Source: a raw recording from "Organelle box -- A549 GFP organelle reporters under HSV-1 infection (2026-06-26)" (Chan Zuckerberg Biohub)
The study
Live A549 human lung adenocarcinoma cells, each well carrying one GFP-tagged organelle marker, were left uninfected or given mCherry-tagged herpes simplex virus 1 (HSV-1) at MOI 3 and imaged on a spinning-disk confocal.

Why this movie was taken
It is one of 32 infected fields (wells B1, C1) for the NPM1 marker, with 9 uninfected fields (well A1) as control; the collection is a survey of organelles during infection, and this field was not chosen for what it shows. Four panels of one field: top left, GFP-NPM1 (nucleolus marker), a maximum projection that may not span the cells' whole depth; top right, label-free phase, one plane; bottom left, the virus's mCherry, which fills infected cells, one plane; bottom right, Hoechst (DNA), one plane. Seven frames, at 0, 3, 6, 9, 12, 15 and 18 h after virus was added; 0.352 µm per pixel. Contrast is fixed, with gamma 0.7, and the brightest parts can saturate. Bleaching, drift and focus are uncorrected. Cells can move, divide or detach unseen between frames, and fields of one well may overlap.

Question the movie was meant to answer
Do the NPM1 signal, the DNA stain, the viral mCherry and cell shape change over 18 h after virus is added, and if so when and in which cells?

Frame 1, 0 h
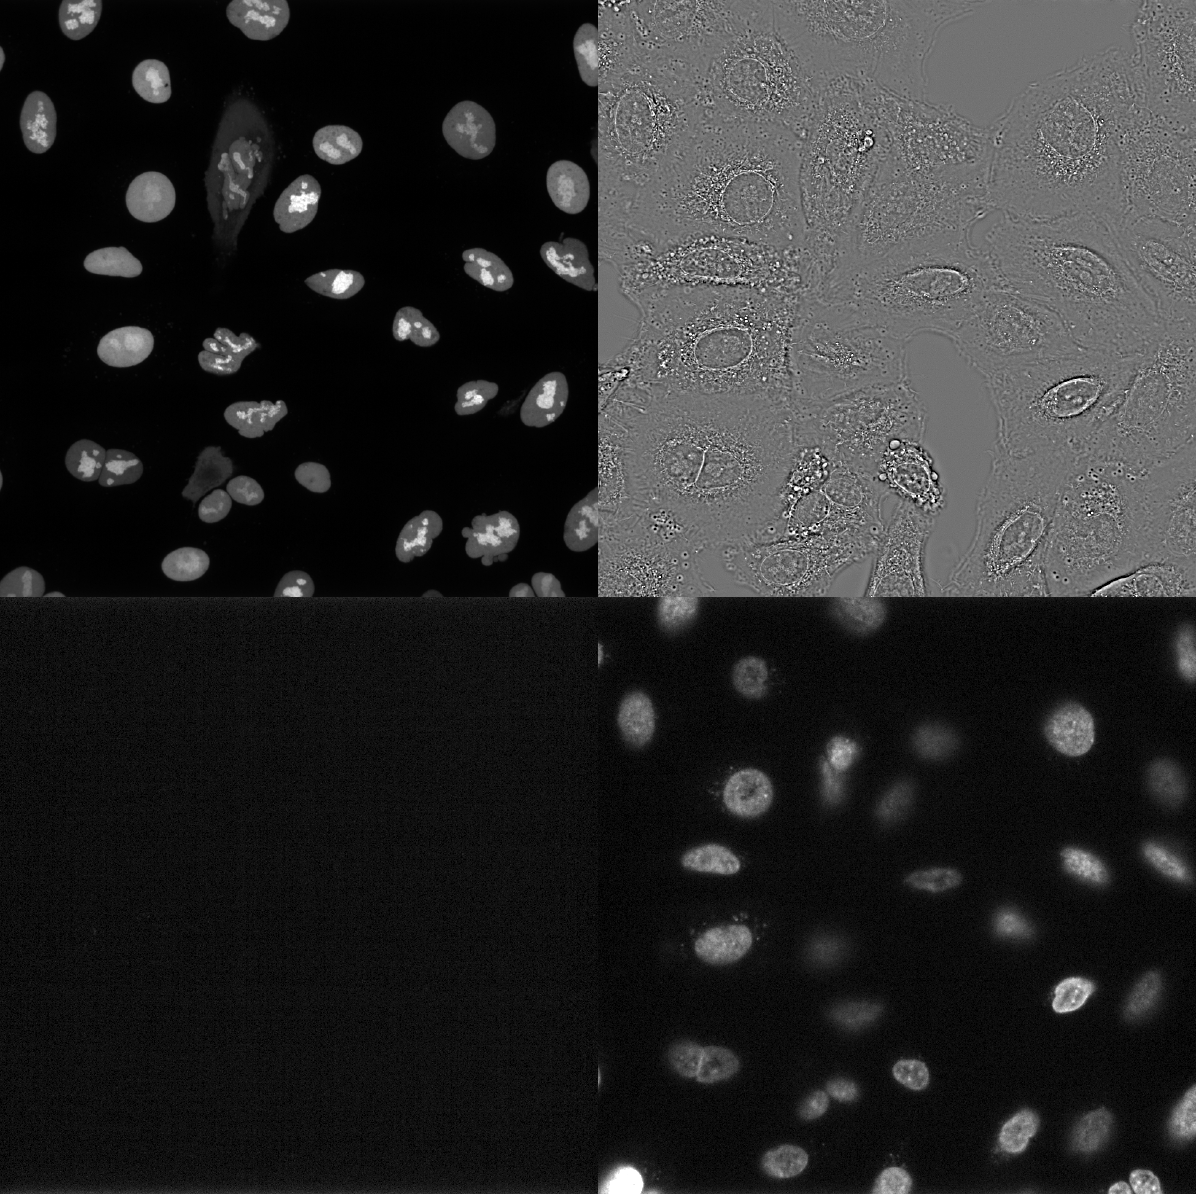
NPM1 (nucleophosmin) is an abundant protein that shuttles between nucleolus and nucleoplasm. It concentrates in the nucleolus's outer granular component, where ribosomal subunits are assembled, so GFP-NPM1 reports how that compartment is organised. HSV-1 delivers its genome into the nucleus, then transcribes and replicates it there. In other work, its replication compartments enlarge and push host chromatin to the nuclear edge (PMC6832731), and the viral protein UL24 helps redistribute nucleolar NPM1 (PMC3019417). The experiment asks whether and when these A549 cells do this, with mCherry marking cells that express viral genes.

At 0 h, no cell shows mCherry above background. This fits virus that has only just been added, since the reporter must still be expressed, but it cannot show which cells have taken up virus. Most cells are flat and spread, with small gaps in the sheet, and Hoechst fills their oval nuclei; blurred nuclei are probably out of the single plane.

Nucleoli already differ among cells. Many nuclei hold bright, lobed NPM1 masses, while several have mostly diffuse NPM1 with faint nucleoli. One elongated cell also carries it in the cytoplasm, probably because it has recently left mitosis, as newly divided daughters in uninfected wells show the same pattern. A few cells are vesicle-filled. One nucleus is intensely Hoechst-bright, but its NPM1-marked nucleoli are intact and its cell is spread, so it is not obviously dying. This variation precedes viral expression, so later changes must be judged cell by cell.

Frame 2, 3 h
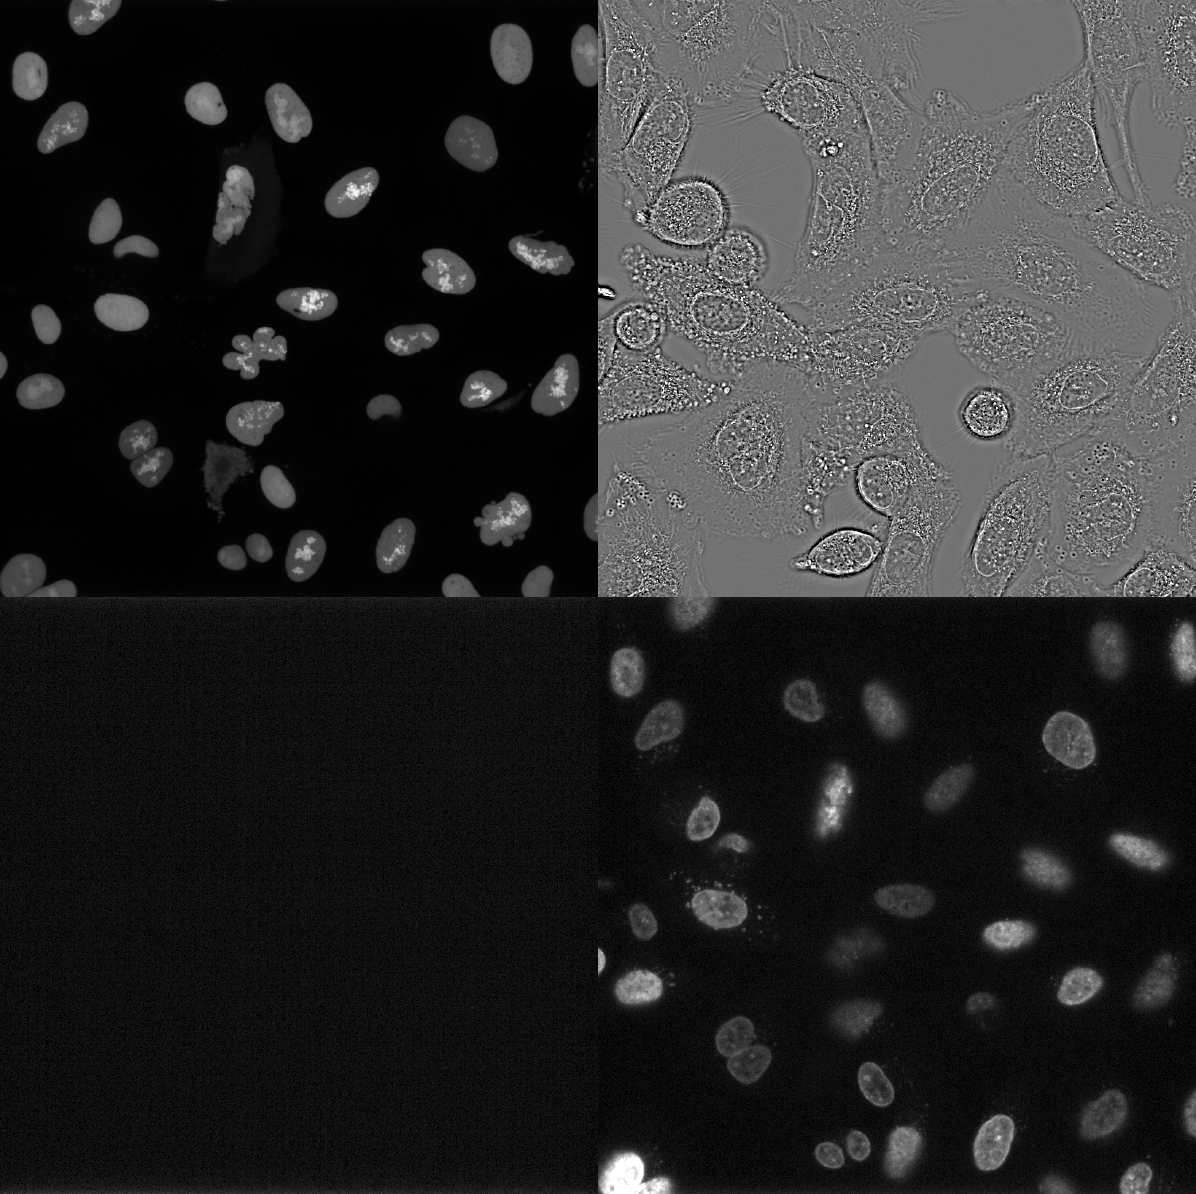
Nucleoli are loosening in many cells before any cell shows mCherry above background. Compact, lobed NPM1 masses have become thinner clusters of small granules: the brightest NPM1 signal fell from about 3.3 to 1.8 times the nucleoplasmic level in the median nucleus. The nucleoplasm itself is on average no brighter, so the released protein does not visibly build up there. Several nuclei with faint nucleoli at 0 h are now almost uniform. NPM1 is probably leaving the granular component as ribosome production slows. Nuclei in two uninfected fields keep compact nucleoli and their NPM1 brightness over the same 3 h, so Hoechst and illumination alone do not explain this. Virus entry or early viral proteins are the likelier cause, although stress from the inoculum remains possible.

The elongated cell's cytoplasmic NPM1 has fallen to about a third while its folded nucleus has gained roughly 40% in mean signal, which fits nuclear import, as after mitosis, rather than cell spreading alone.

The sheet has also opened slightly: some cells are round, and thin retraction fibres border widened gaps. The rounded cells' Hoechst signal shows nuclei rather than condensed mitotic chromosomes, so adhesion loss or stress fits better than division. Most nuclei show no clear chromatin pushed to the edge or central replication-compartment void.

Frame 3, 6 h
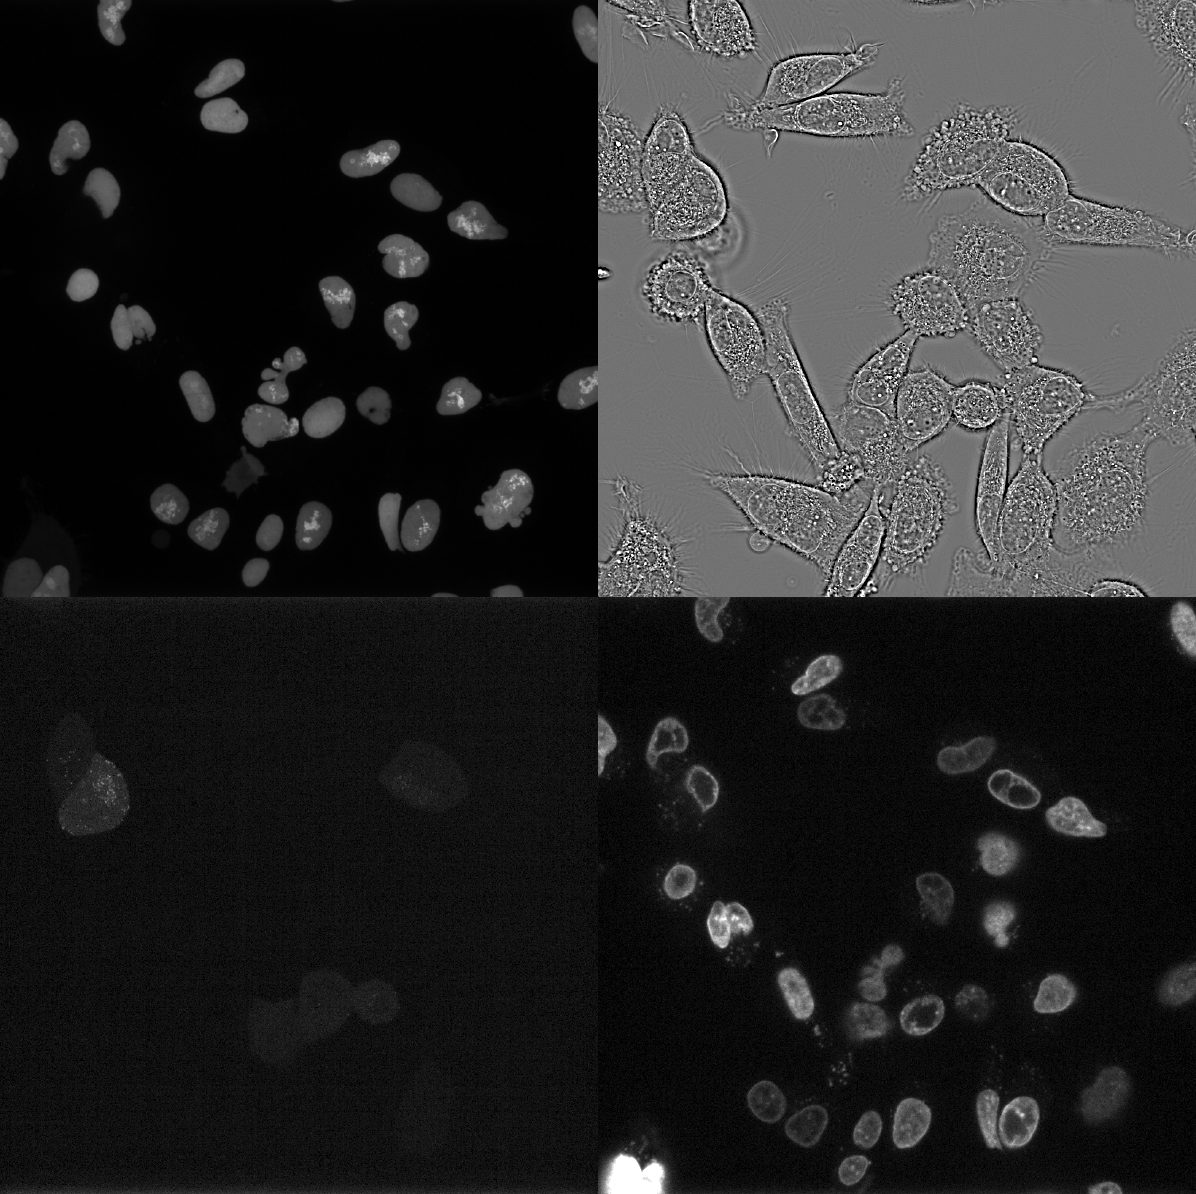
Viral gene expression is now detectable in a minority of cells, and their nuclei are being reorganised. mCherry is faint in about seven cells and brightest in one of a touching pair. In that cell and two other clearly positive ones, NPM1 is nearly uniform and Hoechst forms a rim around dark interior spaces, fitting replication compartments that displace chromatin, though the viral DNA is not labelled here.

One traceable nucleus, beside the multi-lobed one, held many NPM1 granules at 3 h. It is now mostly diffuse and its cell faintly positive, so NPM1 dispersal probably accompanies infection. Several mCherry-negative cells also have uniform NPM1, some with hollow Hoechst. They may be infected below detection, but some nuclei were nearly uniform at the start. Granules persist in other traced nuclei, so the early loosening did not always progress.

Nearly all cells have narrowed or rounded, leaving retraction fibres, and the area they cover has dropped from about 88% to 62% of the field. mCherry-negative cells do this too, so retraction does not depend on detectable reporter. Cells in two uninfected fields instead go on filling their gaps over these hours, so routine imaging stress is an unlikely cause; undetected infection or a response to the inoculum fits better.

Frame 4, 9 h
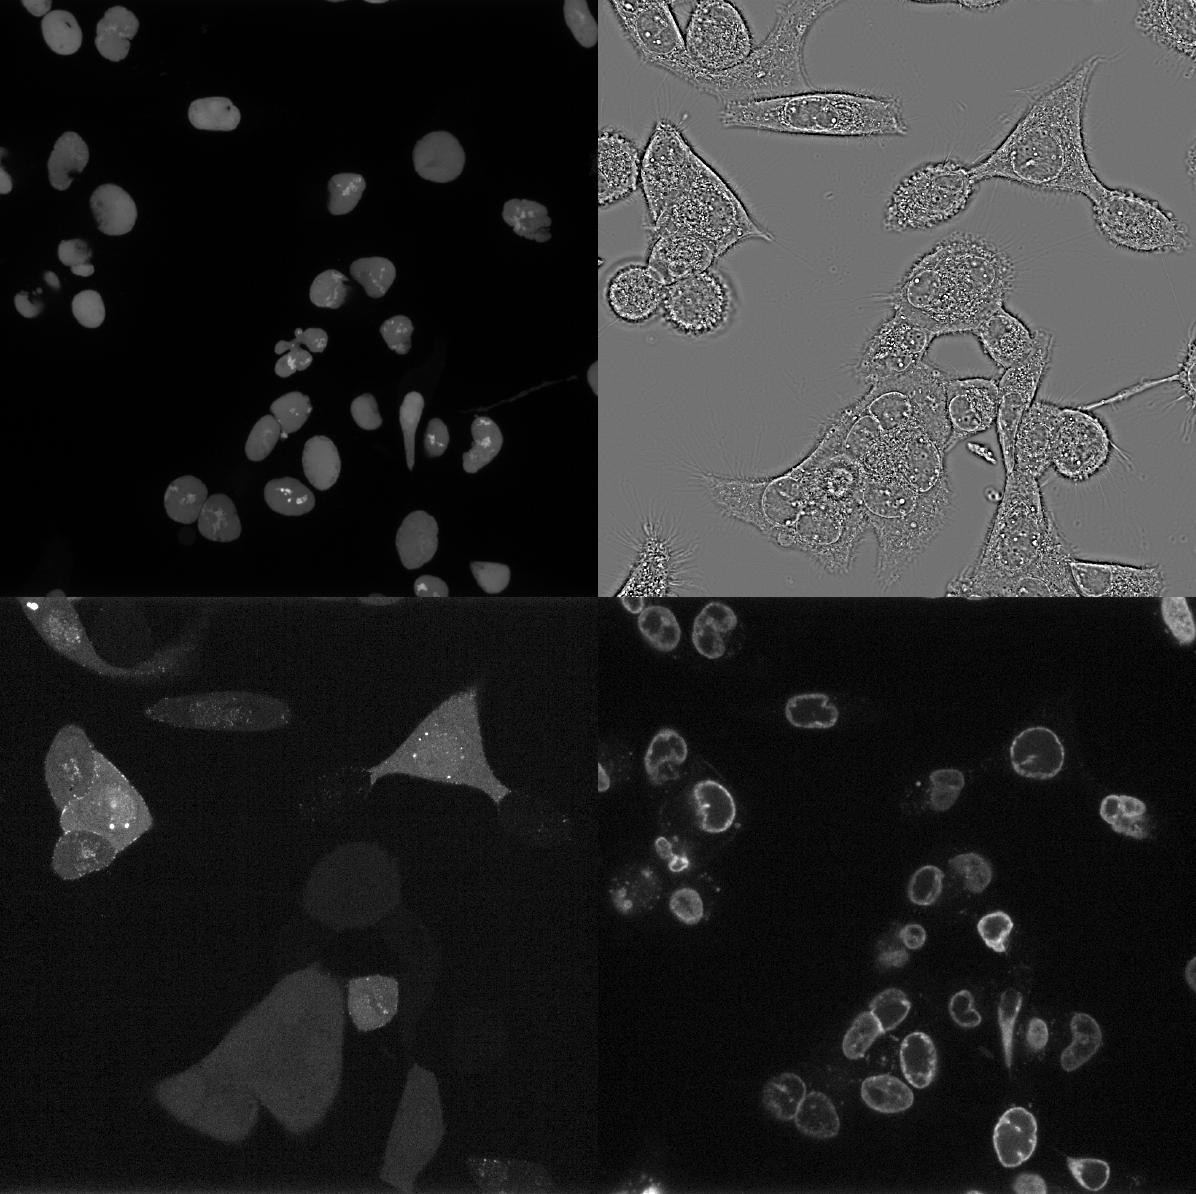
Viral expression has risen and spread, and infected cells are probably fusing. A triangular cell, a touching cluster and several others show clear mCherry, some with bright puncta. In the triangular cell, the nucleus is large and round, NPM1 is nearly uniform and Hoechst is confined to a thin, almost continuous rim, fitting expanding replication compartments.

In the central group, even mCherry fills a spread region containing six nuclei, with few visible boundaries. At 6 h this was several outlined cells, some faintly positive and some negative; now the formerly negative end matches the formerly positive end. Separate cells with similar expression remain possible, but a syncytium is the simpler reading: in other work, HSV-1 glycoproteins can join neighbouring cells. Two of the nuclei, the dimmest in NPM1, already shared one cell at 0 h, so the six represent at most five cells. Reporter sharing explains why one nucleus has uniform NPM1 and a marked Hoechst rim while others keep granules, and cytoplasmic mCherry no longer stages each nucleus. Just above, two cells that were separate at 6 h now form one rounded, evenly labelled unit with two nuclei, probably a second fusion.

Granules also persist in several faint or negative cells. A few cells have spread again, but the total area covered has fallen further, to about 54%, so retraction has not reversed overall; two mCherry-negative cells remain rounded.

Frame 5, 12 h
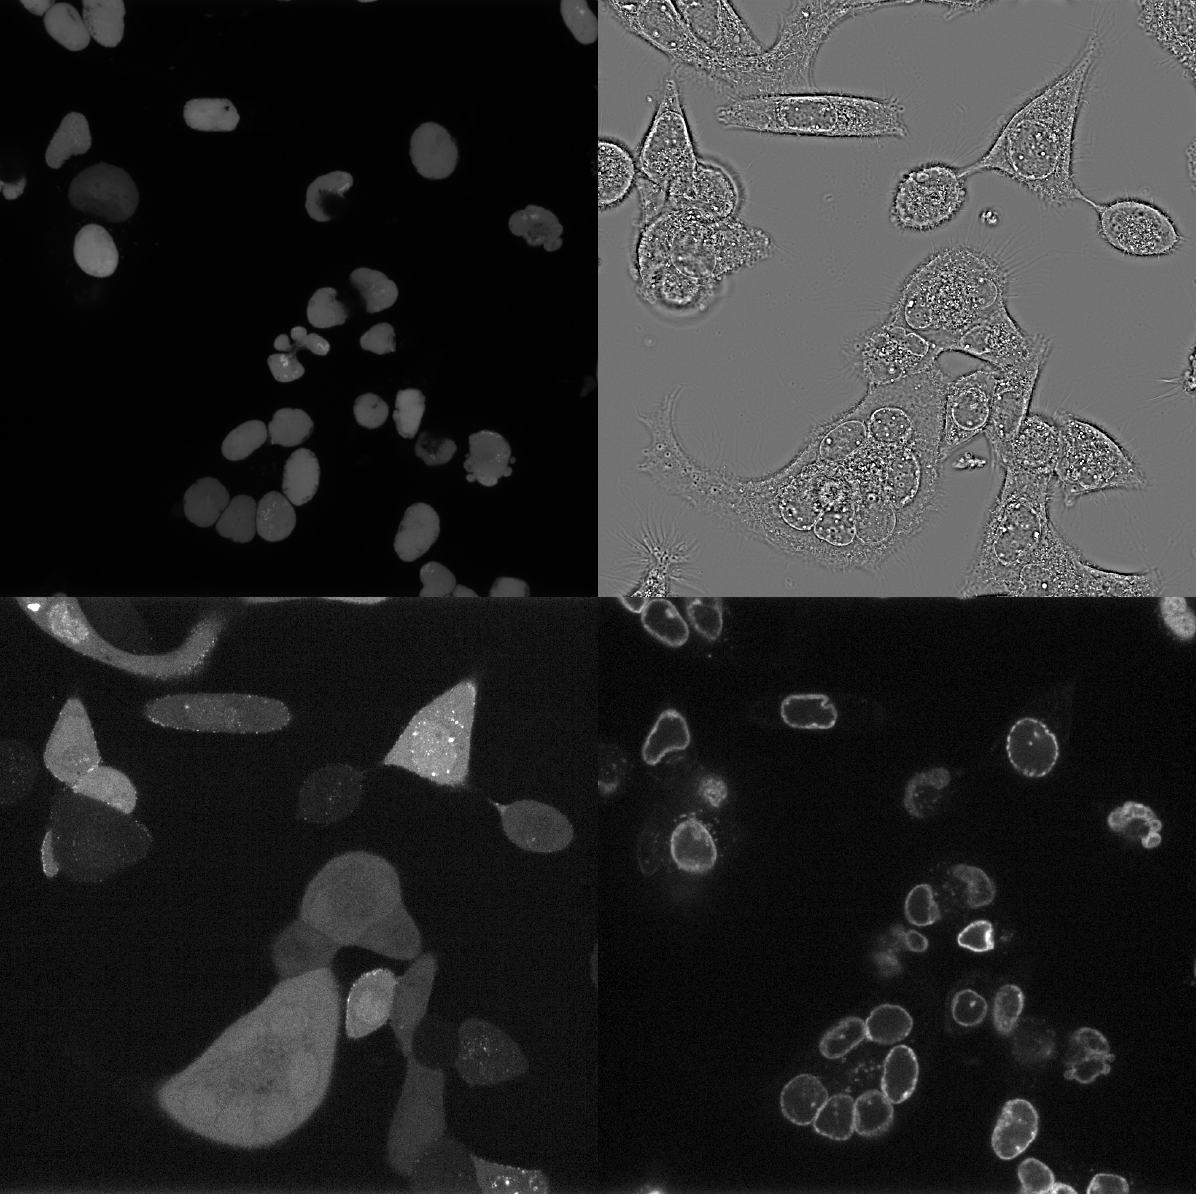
Infection is now affecting nearly the whole field, and a first cell no longer holds NPM1 in its nucleus. The cell brightest in mCherry at 6 h, below the tapered cell, had nuclear NPM1 at 9 h; it now carries NPM1 faintly throughout, which fits a leaking nuclear envelope or failed import. The triangular cell still retains NPM1, although its Hoechst rim, nearly continuous at 9 h, has broken into beads.

A syncytium also looks more likely. In the central group, mCherry has risen as one continuous sheet, the earlier notch in its outline has closed, and six nuclei now curve around granular shared cytoplasm. Such regrouping after fusion is probably driven by the cytoskeleton. Nuclei that kept NPM1 granules at 9 h are now mostly uniform with Hoechst rims, so they have converged on a similar stage, perhaps by sharing viral proteins or genomes. Nearby, brightness steps separate the two-nucleus upper unit from the lobes on either side, so fusion is not general.

Both cells tethered to the triangular cell have gained mCherry, as have the upper cells, where nuclear granules have largely gone. This could be delayed expression or spread from neighbours.

In a lower cell with punctate mCherry, the nucleus is blebbed with lumpy Hoechst. It is probably the same nucleus that carried marginal buds from 0 to 6 h, before any reporter, so blebbing there is not clear viral damage. A few granules persist in the multi-lobed nucleus.

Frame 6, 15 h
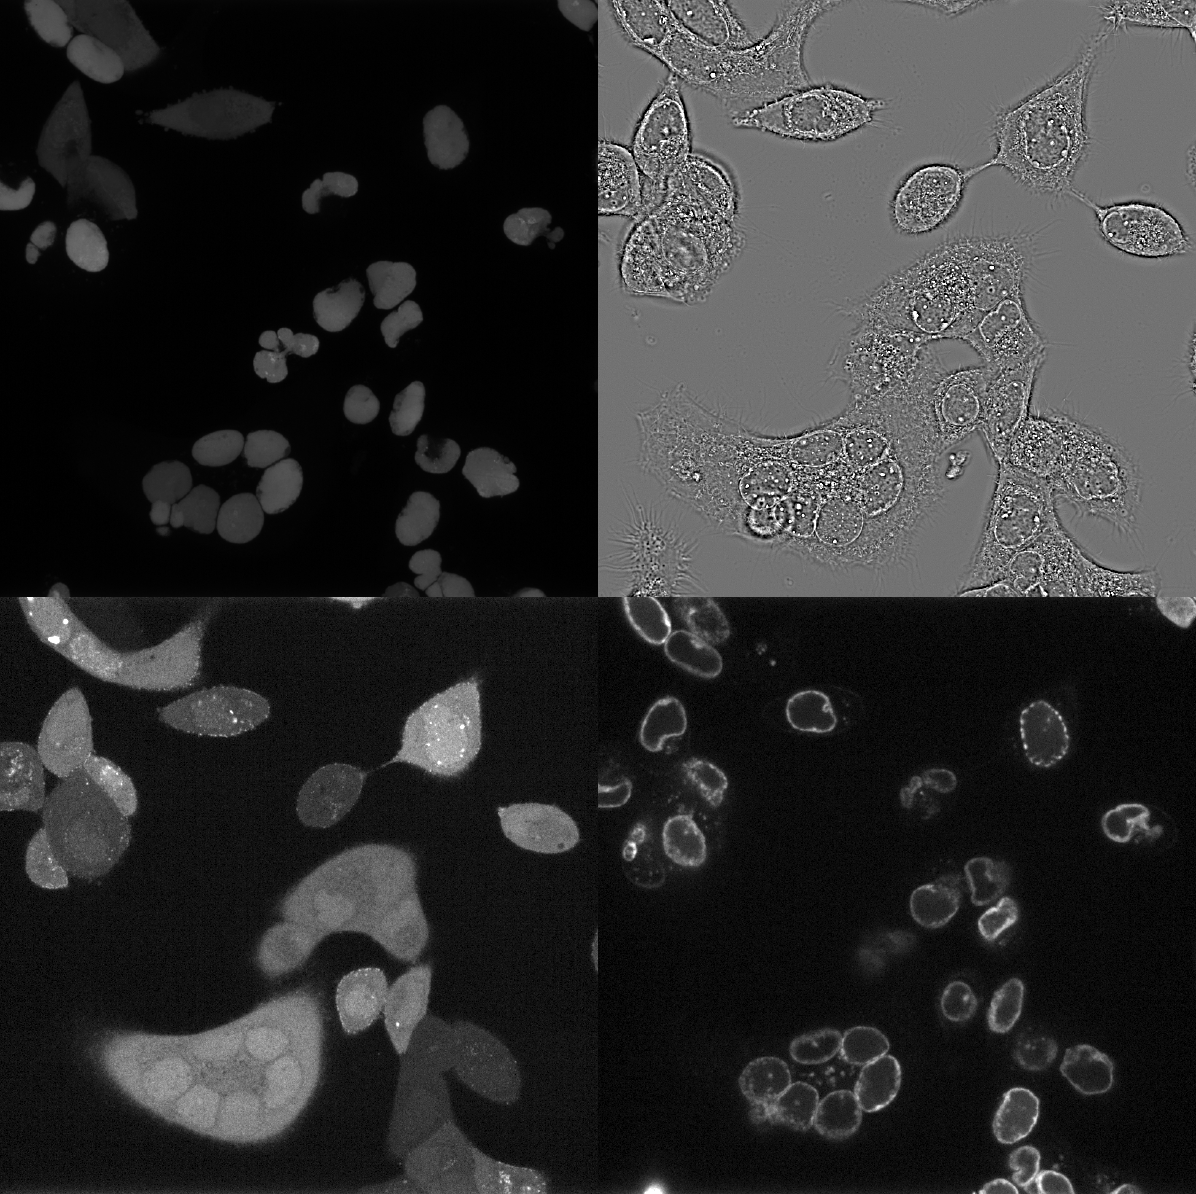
More nuclei can no longer retain NPM1, suggesting leaking nuclear envelopes. In the isolated spindle cell, NPM1 was confined to the nucleus at 12 h; its nuclear signal has since fallen about fourfold and now nearly equals that in the cytoplasm of the shortened cell, while a continuous Hoechst rim persists. A large opening would let soluble NPM1 escape while chromatin stays put; widened nuclear pores, reported at 16 h in other HSV-1-infected cells (PMC6584977), or failed import are alternatives. The tapered cell changed likewise, as did a weakly labelled cell at the upper edge of the field. mCherry level does not predict this: that upper-edge cell has more than tenfold less mCherry than the triangular cell, which keeps NPM1 nuclear despite its beaded Hoechst rim.

In the upper group, mCherry in the two-nucleus centre and both lobes has converged to within about 10%. Similar levels alone do not show fusion: the right lobe is still faintly outlined and the left is pinched off, so these may be separate cells. The large syncytium keeps its ring of nuclei, where mCherry now exceeds the cytoplasmic level, perhaps because organelles exclude it from cytoplasmic volume.

The blebbed nucleus in the punctate cell is smoother, with a clearer Hoechst rim, so it is not progressing to fragmentation.

